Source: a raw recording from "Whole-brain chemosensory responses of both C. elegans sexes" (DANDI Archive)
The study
Adult C. elegans hermaphrodites and males (NeuroPAL strain with GCaMP6s in all neuronal nuclei) were held in the U-shaped trap of a microfluidic chip while food, pheromone, odour, salt, osmotic and toxic cues were flowed past the nose in random order, to compare chemosensory responses across the brain between the sexes.

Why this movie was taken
It is one of many recordings in that collection and was not chosen for what it shows. One adult hermaphrodite receives 800 mM sorbitol (osmotic stress) from 15.4 to 30.5 s, its first presentation in the recording, with buffer before and after. Left panel: whole field, head on the left (nose up), tail on the right, mid-body out of view; green is GCaMP6s (brighter means more calcium), magenta a calcium-insensitive red marker of neuronal nuclei. Small specks along the body can be gut autofluorescence. Right panel: the same head enlarged 2x, GCaMP6s alone in gray. The clip has 160 frames, 0 to 59.77 s (about 0.38 s apart); left-panel pixels are 0.4 µm. Each frame is a maximum projection of 23 smoothed planes, so nuclei at different depths can overlap. Contrast is fixed; motion and bleaching are uncorrected. No neuron is labelled by name.

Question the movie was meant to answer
Does calcium in head or tail neuronal nuclei change around sorbitol delivery or removal, and if so where and when?

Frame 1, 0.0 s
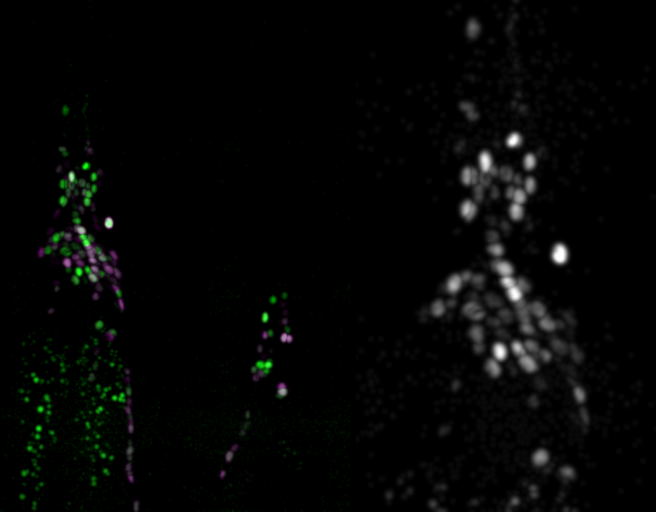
The chemosensory circuit of an adult hermaphrodite is in buffer, about 15 s before its first sorbitol pulse, so this frame sets the baseline. Neuronal nuclei crowd into an anterior head group and a larger posterior group, joined by a narrow waist where the nerve ring's synaptic neuropil probably lies. Motor neuron nuclei continue as a single file along the ventral cord, and the tail holds its own small ganglia. The punctate signal behind the head is probably gut autofluorescence.

In other work, hyperosmotic stimuli are detected mainly by the paired ASH neurons, whose cilia open at the nose. TRPV channels (OSM-9/OCR-2) help depolarise them, calcium enters, and ASH drives command interneurons such as AVA to trigger reversal. The trap limits movement, so the circuit's response must be read from nuclear GCaMP6s, which follows cytoplasmic calcium with some lag.

Nuclei already differ widely in GCaMP6s brightness, with strong ones in both head groups and the tail. One frame cannot separate tonic calcium from sensor expression; the isolated nucleus beside the head is bright in both GCaMP6s and the red marker, so its brightness alone does not indicate activity. The test is which nuclei change when sorbitol arrives or leaves.

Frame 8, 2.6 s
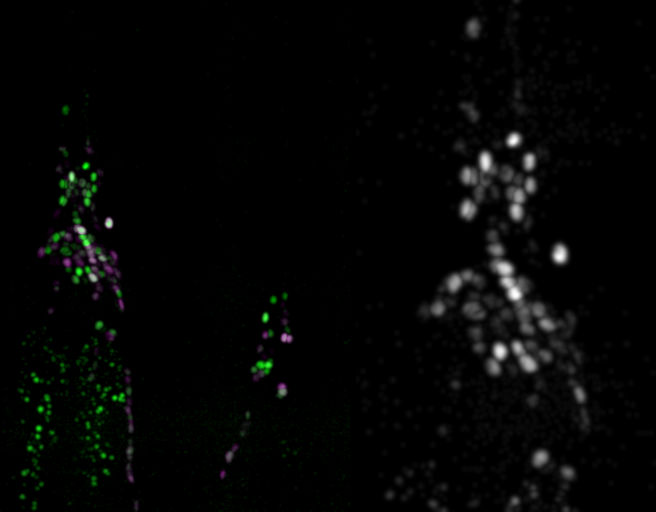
The posterior head network is already changing state in plain buffer, so this is not a resting brain. Within 2.6 s one set of neurons loses signal: the dorsal flank nucleus ahead of the bright rear one and a nucleus ventral of centre in the rear fall by about 40%, and the front of the ventral cord falls less. A second set gains 20-30%, including the front of the midline chain and a bright nucleus on the ventral side of the rear. The head does not measurably move, and bleaching cannot raise any cell, so opposite changes among fixed neighbours are best read as calcium being redistributed between two groups of neurons.

The signal labelled as the calcium-insensitive marker changes together with the one labelled GCaMP6s in these nuclei, so it is not behaving as a stable reference. The anterior head group's brightest GCaMP6s-labelled nuclei hold steady.

In other work, forward and backward command groups alternate spontaneously in this opposing way (PMC13661047 describes anti-correlated AVA and RME groups). Such a switch is plausible here, but no cell is named.

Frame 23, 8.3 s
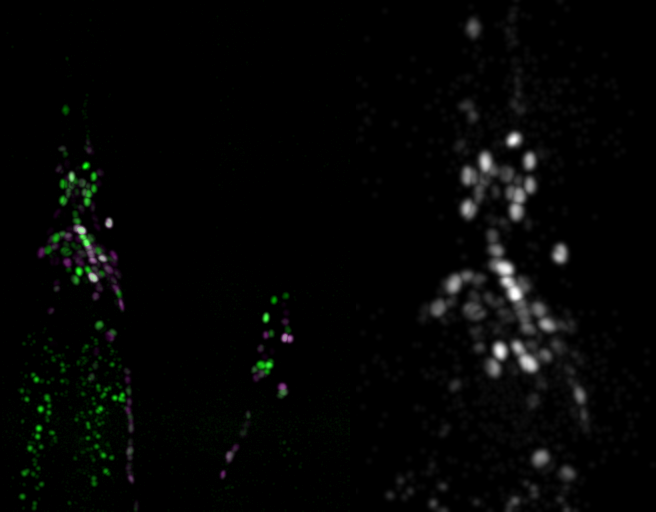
The two opposing groups of posterior head neurons finish changing places before any sorbitol arrives. The set that was falling keeps losing signal, with the dorsal flank neuron down to about a quarter of its starting GCaMP6s-labelled level, while the front of the midline chain and two nuclei on the ventral side rise and then level off. This looks like the end of a spontaneous switch in network state.

The isolated neuron beside the head loses about a third of its signal in these 6 s. Its marker-labelled signal looks unchanged, but it sits at the display ceiling for most of this time and so cannot serve as a control. Falling calcium is likely because bright neighbours gain or hold signal over the same seconds. Recovery from earlier activity, or from a response to the imaging light, would both fit.

A faint nucleus just behind the posterior head group fires a brief event near 5 s, seen in the marker-labelled signal: it more than doubles in under a second and decays over several seconds. That fast rise and slow decay is typical of GCaMP6s and hard to expect from an inert marker.

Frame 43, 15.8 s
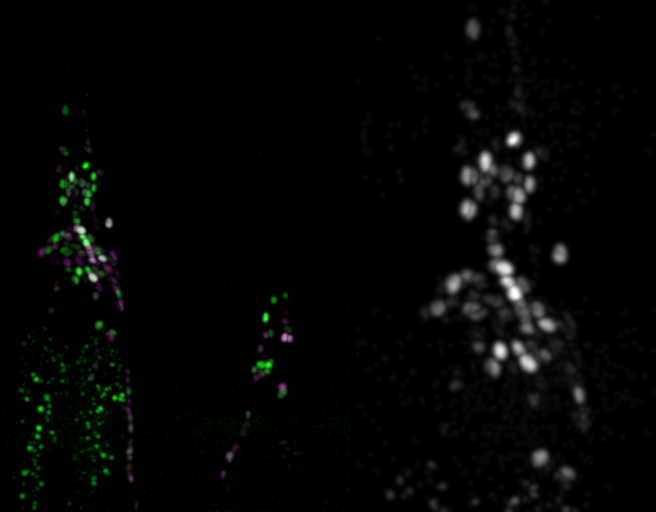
The head network has settled into one state as sorbitol delivery begins. The ventral-side nuclei and the midline chain hold a high plateau, while the opposing set, including the dorsal flank and rear neurons, drifts slowly to a low level. No broad switch occurs in these 7 s, so the baseline is now quieter than at the start of the clip.

The isolated neuron keeps losing signal, by about a quarter, more slowly than before. Its marker-labelled signal, now below the display ceiling, falls too. That fits calcium relaxing toward rest, with bleaching perhaps contributing, but this signal cannot be used to exclude movement or focus.

This frame comes only about 0.4 s after the scheduled switch, so fluid must still reach the nose and calcium must still rise in sensory neurons and their nuclei. The absence of a clear response says nothing yet about whether the worm senses sorbitol. Sharp changes in the next few seconds should stand out against these slow trends.

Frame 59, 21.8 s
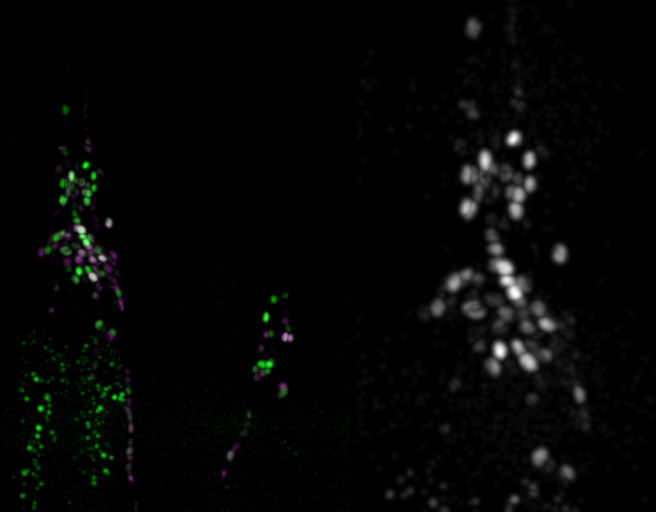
Several head neurons change sharply about 1 s after the scheduled switch, the timing expected of a sensory response plus fluid arrival. In the dorsal-central posterior head group, one nucleus or two overlapping ones rise about six-fold in the marker-labelled signal, peak near 17.7 s and already decline by 21.8 s, as in an adapting neuron. A central nucleus behind them rises roughly four-fold. An anterior neuron on the ventral side, ahead of the anterior group, more than doubles and stays high, and one inside that group also rises. Just behind the midline chain, a nucleus loses about half its signal, so inhibition or lost tonic drive accompanies excitation. A dorsal arm neuron begins to climb at about 20 s.

The same dorsal-central cells gain only a quarter to a half in the GCaMP6s-labelled signal. An inert marker cannot change more than the calcium sensor in the same nucleus, so the two labels are probably exchanged here, with some calcium signal leaking into the other channel.

ASH is the leading osmosensor, and ADL also contributes (PMC10050701), but no responding cell is named. The responses extend beyond one local cluster, and one presentation cannot exclude coincidence.

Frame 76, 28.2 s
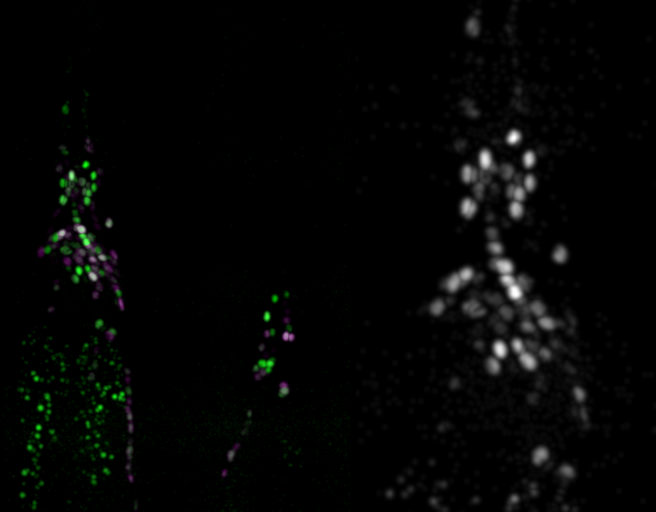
The response widens into slower circuit activity during the second half of the pulse. The dorsal arm neuron, which began to climb near 20 s, reaches about five times its pre-sorbitol level in the marker-labelled signal and 2.4 times in the other, while its immediate neighbour stays steady in the GCaMP6s-labelled signal. An onset about 5 s after the switch and a rise lasting several seconds suit a neuron integrating circuit input better than a primary osmosensor, although spontaneous activity is possible.

The early dorsal-central cells have lost more than half of their peak increase, consistent with adaptation during continued sorbitol. The anterior neuron ahead of the anterior group falls only slightly, so it follows the stimulus more tonically. The nucleus behind the midline chain stays low.

A broader switch also begins: from about 24-26 s the ventral-side neurons start to fall, while the front ventral cord nucleus and one tail nucleus start to rise, the latter doubling by 28.2 s. The faint neuron behind the head group gives another brief event near 24 s. Activity is therefore not confined to a few posterior head cells.

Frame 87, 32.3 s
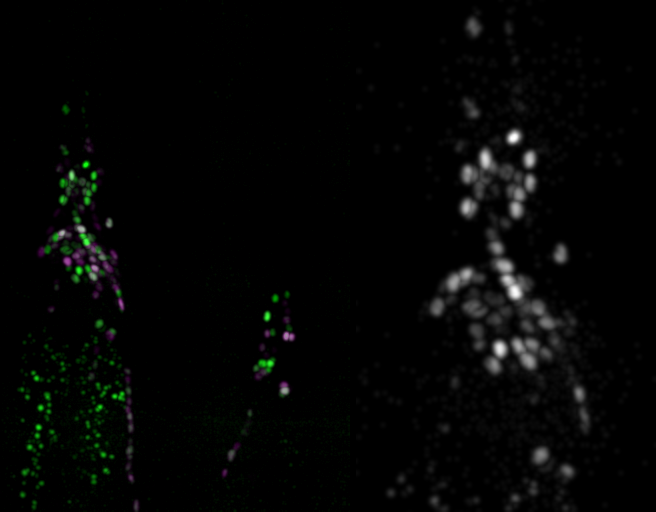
The head network switches state while sorbitol is still arriving. One set of neurons rises together: the dorsal flank cell ahead of the bright rear nucleus, a cell ventral of centre in the rear, a central cell, a small one beside the dorsal arm, a faint one near the waist, and the front ventral cord nucleus. Most begin at about 28-29 s, before the scheduled 30.5 s return to buffer, so this cannot be an off-response. The midline chain and ventral-side nuclei fall over the same seconds by about a quarter to a third, and several anterior group neurons also decline. A tail nucleus rises with the first set.

Opposite changes across fixed neighbours, in head and tail together, favour a circuit-wide change of state over a depth shift. In other work, backward command neurons and A-type motor neurons rise together while a forward group falls, so such a state is plausible, though no behaviour or identity confirms it. Prolonged sorbitol could trigger it, or it could be spontaneous.

The anterior neuron that stayed raised during the pulse begins to weaken around the switch. The bright rear nucleus itself is unchanged.

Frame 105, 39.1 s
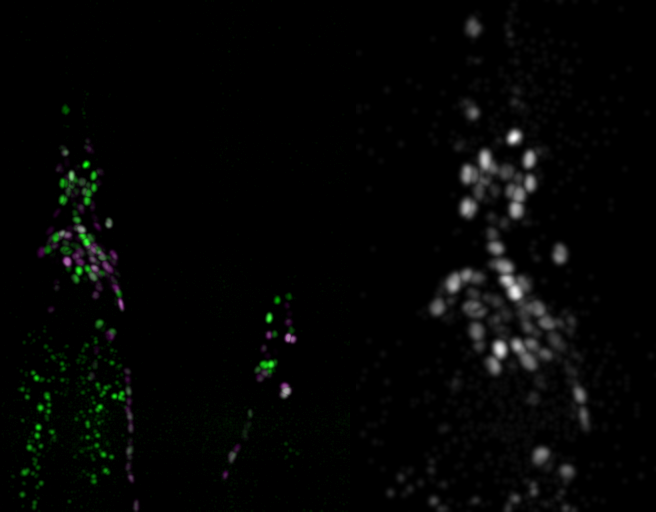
A neuron ahead of the anterior head group, on its dorsal side, turns on after sorbitol leaves. It is flat through buffer and the entire pulse, begins to rise at about 35 s, some 4.5 s after the scheduled switch, and gains about ten-fold in the marker-labelled signal by 39.1 s, with a smaller rise in the GCaMP6s-labelled signal. An off-response or rebound from inhibition is the simplest reading, although its delay is longer than that of the early sorbitol responses.

The network state that began before removal reaches its peak at about 34-37 s. The dorsal flank cell belongs to this set and was already rising before the switch, so its brightness is not an off-response. The central and ventral-of-centre rear cells now start to fall, while the opposing midline and ventral-side neurons reach their lowest level near 39 s.

The dorsal arm neuron loses signal, and the tonic anterior neuron returns to baseline, which strengthens the latter's link to sorbitol. The neuron behind the head group gives another brief event near 34 s. Tail nuclei share the state change: one holds at the display ceiling until about 38 s.

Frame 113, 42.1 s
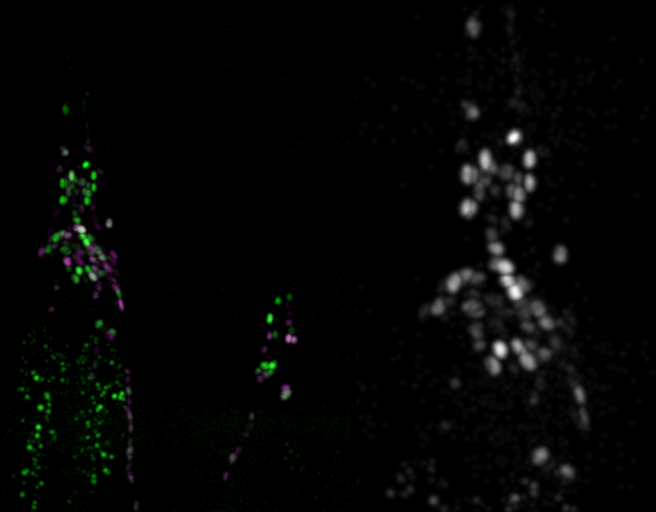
The head network switches back to its earlier state about 9 to 12 s after the scheduled removal. The central neuron and the one ventral of centre in the rear lose about half their signal between 39.1 and 42.1 s, and the dorsal flank cell begins to follow. The front of the midline chain and the ventral-side nuclei recover just as quickly, nearly doubling from their low point in the marker-labelled signal. This is a coordinated reversal between opposing groups, too late and too broad for a direct sensory off-response, and its timing could be set by the circuit itself.

A tail nucleus that rose with the first group falls by about 40%, starting near 39 s. The tail shifts at that moment, so part of its abrupt first drop could be movement, but the fall matches the head cells in direction and timing.

The anterior neuron that turned on after sorbitol removal is still strengthening and approaches its peak. Its course is separate from the network switch, which supports a distinct response. The dorsal arm neuron continues to fall. The front ventral cord nucleus dims slightly.

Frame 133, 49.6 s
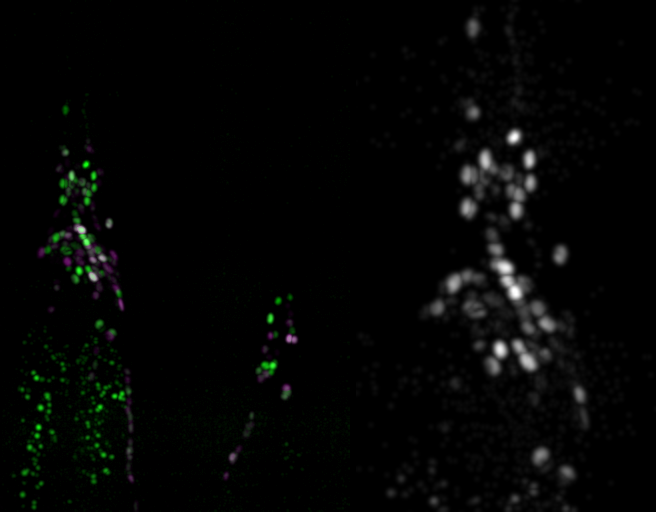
The network completes its return to the earlier state 12 to 19 s after the scheduled return to buffer. The ventral-side neurons and the rest of the midline chain regain their high plateau, while the dorsal flank and ventral-of-centre rear neurons decay toward baseline. Both groups move together in opposite directions, so the dorsal flank cell's fall is part of a circuit-wide switch rather than the end of an isolated transient.

The change reaches the rear of the body. Neurons at the back of the ventral cord, where it enters the tail, begin to rise at about 43-46 s and gain two- to three-fold or just under two-fold by 49.6 s, while a tail nucleus that belonged to the previous state halves. Opposite changes in neighbouring tail cells are hard to explain by tail movement alone. Motor neurons of the newly active state are plausible candidates, but none is identified.

The anterior neuron that turned on after sorbitol removal peaks near 43 s and slowly decays, as calcium is cleared or its drive adapts. The neuron behind the head group fires once more near 46.5 s.

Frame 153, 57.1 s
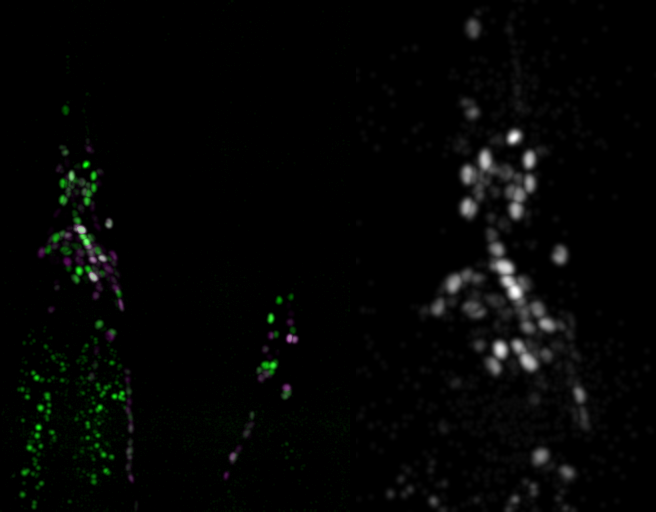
The head network holds one stable state 19 to 27 s after the scheduled return to buffer. The two ventral-side neurons and the front of the midline chain stay on their high plateau, while the opposing dorsal flank and rear neurons remain near their pre-sorbitol level. Slower members of the high group, farther back in the midline chain, are still climbing, and several anterior head neurons rise by about half. The anterior group thus takes part in this state, though its brightest GCaMP6s-labelled nuclei hardly change.

The bright rear nucleus is essentially steady. It has been bright since the start and shows no sustained response to sorbitol.

The anterior neuron that turned on after removal keeps decaying, with about 40% less marker-labelled signal than at the start of this interval. The neuron that fell at sorbitol onset, just behind the midline chain, recovers only slowly and is still well below its earlier level. Lasting suppression is possible, since nearby cells regain theirs. The rear ventral cord neurons stay raised. The isolated neuron has levelled off.

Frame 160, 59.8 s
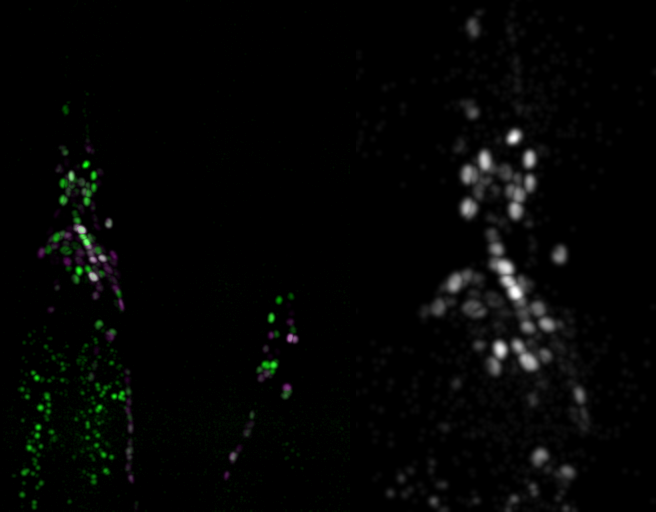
The head network stays in the same state to the end of the clip, about 29 s after the scheduled return to buffer. The ventral-side neurons and midline chain remain high and the opposing dorsal flank and rear neurons low, while the rear ventral cord neurons stay raised. The anterior neuron that turned on after removal is still decaying, and the isolated neuron is steady. No cell is newly recruited.

Across the recording, three kinds of change stand out. A few head neurons responded about 1 s after sorbitol delivery, some transiently, one through the pulse and one by falling. A dorsal arm neuron followed from about 20 s. One anterior neuron responded some 4.5 s after removal. Separately, two opposing groups of head neurons, joined by tail and ventral cord cells, switched state at the start, late in the pulse and again after removal; the first switch, in buffer, shows that sorbitol is not required. These changes are largest in the signal labelled as the inert marker, so the channel labels are probably exchanged. Repeated pulses and neuronal identities would be needed to assign each response.

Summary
Osmotic stress is known to be sensed mainly by ASH, with help from ADL (PMC10050701). In this trapped worm, several head neurons changed about 1 s after sorbitol was switched on, a dorsal arm neuron followed from about 20 s, and one anterior neuron turned on about 4.5 s after removal. Superimposed on these were coordinated switches between two opposing groups of head neurons, joined by ventral cord and tail cells.

The channel labels need caution. The signal labelled as the calcium-insensitive marker shows fast rises, slow decays and up to about ten-fold changes, while the signal labelled GCaMP6s changes far less in the same nuclei. Several anterior neurons vary two- to three-fold in the first and hardly at all in the second. The same asymmetry appears in other recordings of the collection, with no clear case of the reverse. The labels are probably exchanged, with calcium signal leaking into the other channel. The bright, steady nuclei then mostly report a stable marker, including the bright rear nucleus, which shows no response. The two signals falling together in one cell therefore does not show movement.

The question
Yes, calcium probably changed around both delivery and removal. On delivery, dorsal-central cells of the posterior head group rose about six-fold and adapted within the pulse, a central cell rose more than four-fold, an anterior cell stayed raised until removal, and a cell behind the midline chain lost about two thirds of its signal by 26 s. After removal, a cell ahead of the anterior group rose more than ten-fold from about 35 s, peaked near 43 s and decayed. A similarly placed cell responded after removal in one of two other sorbitol worms and in a worm given 450 mM NaCl, but no such response was found with food or 100 mM NaCl. Tail and ventral cord nuclei changed with the network switches, without a clear direct sorbitol response. No cell is named, and one pulse cannot exclude coincidence.

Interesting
1. Two groups of neurons alternate (fairly sure). The switches occur at 0-8 s, 25-38 s and 39-50 s; one starts in buffer and one before removal. Within-group correlations are near 0.9 and between-group correlations near -0.9. They may be backward and forward command states, which are anti-correlated in other recordings (PMC13661047), but that identity is a guess. The head moved by less than half a micrometre during the pulse, so a body roll is unlikely. NeuroPAL identification and many pulses would show whether sorbitol sets the timing.

2. The anterior off-response (moderate confidence) may signal the end of hyperosmotic stress in general, since high salt gives a similar one. Sorbitol and salt matched for osmolarity, with buffer-to-buffer switches, would test this.

3. A neuron just behind the head group fires brief events near 5, 24, 34 and 46.5 s, apparently unrelated to sorbitol. Its identity and function are unknown; longer recordings would show whether it is rhythmic.

4. The isolated neuron falls by more than half in the first 16 s. Its calcium may be decaying after a response to imaging light, which is a guess; varied light and *lite-1; gur-3* mutants would test it.

